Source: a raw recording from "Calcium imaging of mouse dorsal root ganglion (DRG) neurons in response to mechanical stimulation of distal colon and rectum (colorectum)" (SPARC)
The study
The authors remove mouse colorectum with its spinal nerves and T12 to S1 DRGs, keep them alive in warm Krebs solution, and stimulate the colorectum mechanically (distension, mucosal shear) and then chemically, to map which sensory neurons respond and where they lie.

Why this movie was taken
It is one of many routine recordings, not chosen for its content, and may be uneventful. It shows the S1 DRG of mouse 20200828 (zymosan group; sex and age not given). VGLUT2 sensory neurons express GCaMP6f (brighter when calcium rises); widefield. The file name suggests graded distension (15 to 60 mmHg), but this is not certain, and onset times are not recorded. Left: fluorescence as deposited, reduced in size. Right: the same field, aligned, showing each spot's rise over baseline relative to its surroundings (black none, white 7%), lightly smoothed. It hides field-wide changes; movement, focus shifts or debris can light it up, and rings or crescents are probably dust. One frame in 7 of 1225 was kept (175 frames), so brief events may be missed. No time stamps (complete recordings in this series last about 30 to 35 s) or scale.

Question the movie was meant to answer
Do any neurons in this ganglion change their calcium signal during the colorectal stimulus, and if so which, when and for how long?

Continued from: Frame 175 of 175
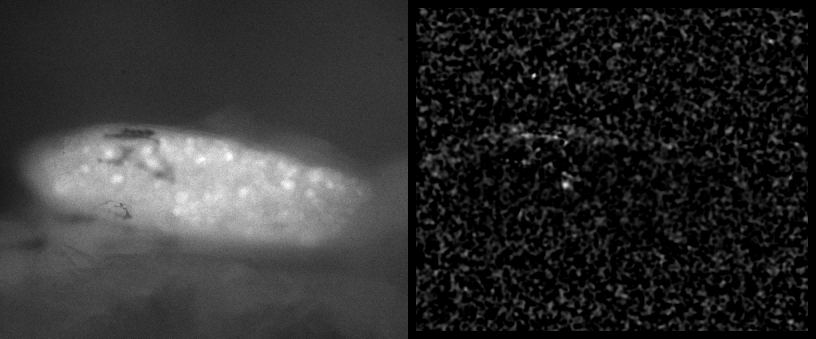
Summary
Sensory neurons in the S1 ganglion send axons to peripheral targets, the colorectum among them. Spikes reaching a soma open voltage-gated calcium channels, so GCaMP6f brightens; calcium removal then dims it. Two neurons did this.

The ganglion was also pulled aside four times, each time for about 24 kept frames with pauses of about 8, and furthest the fourth time. Another recording of this ganglion with the same kind of stimulus moves at the same points, so the pulls very probably mark four pressure steps; earlier work with this type of preparation used 5 s steps of 15, 30, 45 and 60 mmHg (PMC6513768). Assuming about 0.18 s per kept frame, they fall at roughly 1.4–5.6, 7–11.5, 13–17.5 and 19–23 s.

The second neuron, near the middle, fired in every step: its calcium rose within about a second of each pull, fluctuated in bursts, and fell about a second or less after each release, at roughly 2–7, 7.5–12.5, 13–18 and 19–24 s. The first neuron, just below the pigment, was high from the start, declined slowly to baseline by about 10 s, rose briefly near 22–24 s, and rose again from about 28 s to the end.

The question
Yes, two neurons changed their calcium, and one did so in time with the probable stimulus. The second is visible in frames 24, 63, 76 and 126 and quiet in frames 73, 106 and 142; each episode lasted about five seconds. Its signal lags the movement by about half a second and varies while the tissue holds still, whereas somata affected by movement alone step with no lag. It is a good candidate for a low-threshold distension-sensitive afferent. The first, high in frame 1, fading in frame 41 and raised again in frame 175, does not follow the steps. Its first episode lasted about 10 s with its onset missed; its last lasted at least 3 s with its end missed. Pressure was not recorded, so the steps are inferred from movement. Small, deep or field-wide responses could have been missed.

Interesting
The second neuron responds about as strongly to the first step as to the last. A low threshold, perhaps lowered after zymosan, would explain this. I am fairly confident that it follows the distension, but in the other recording of this ganglion it is clearly active in some steps and weak in the third, so its firing is variable or the focus differs. A pressure trace, repeated steps in random order, and saline-treated mice would test threshold and sensitisation.

The first neuron is active before the first pull and again about five seconds after the last. Spontaneous firing is the likeliest reading, and the cell shows no such activity in the other recording. Its brief rise late in the strongest step could be a response or chance. Long recordings without distension, and cutting the nerve, would show where its activity starts.

The brightest resting somata show no convincing rise, and both active cells almost disappear into the haze at rest. Bright cells may simply hold more GCaMP, or supply other targets; they could also be unhealthy. I am unsure, since high baseline hides small fractional changes. Colorectal retrograde tracing, followed by potassium depolarisation, would test target and responsiveness.

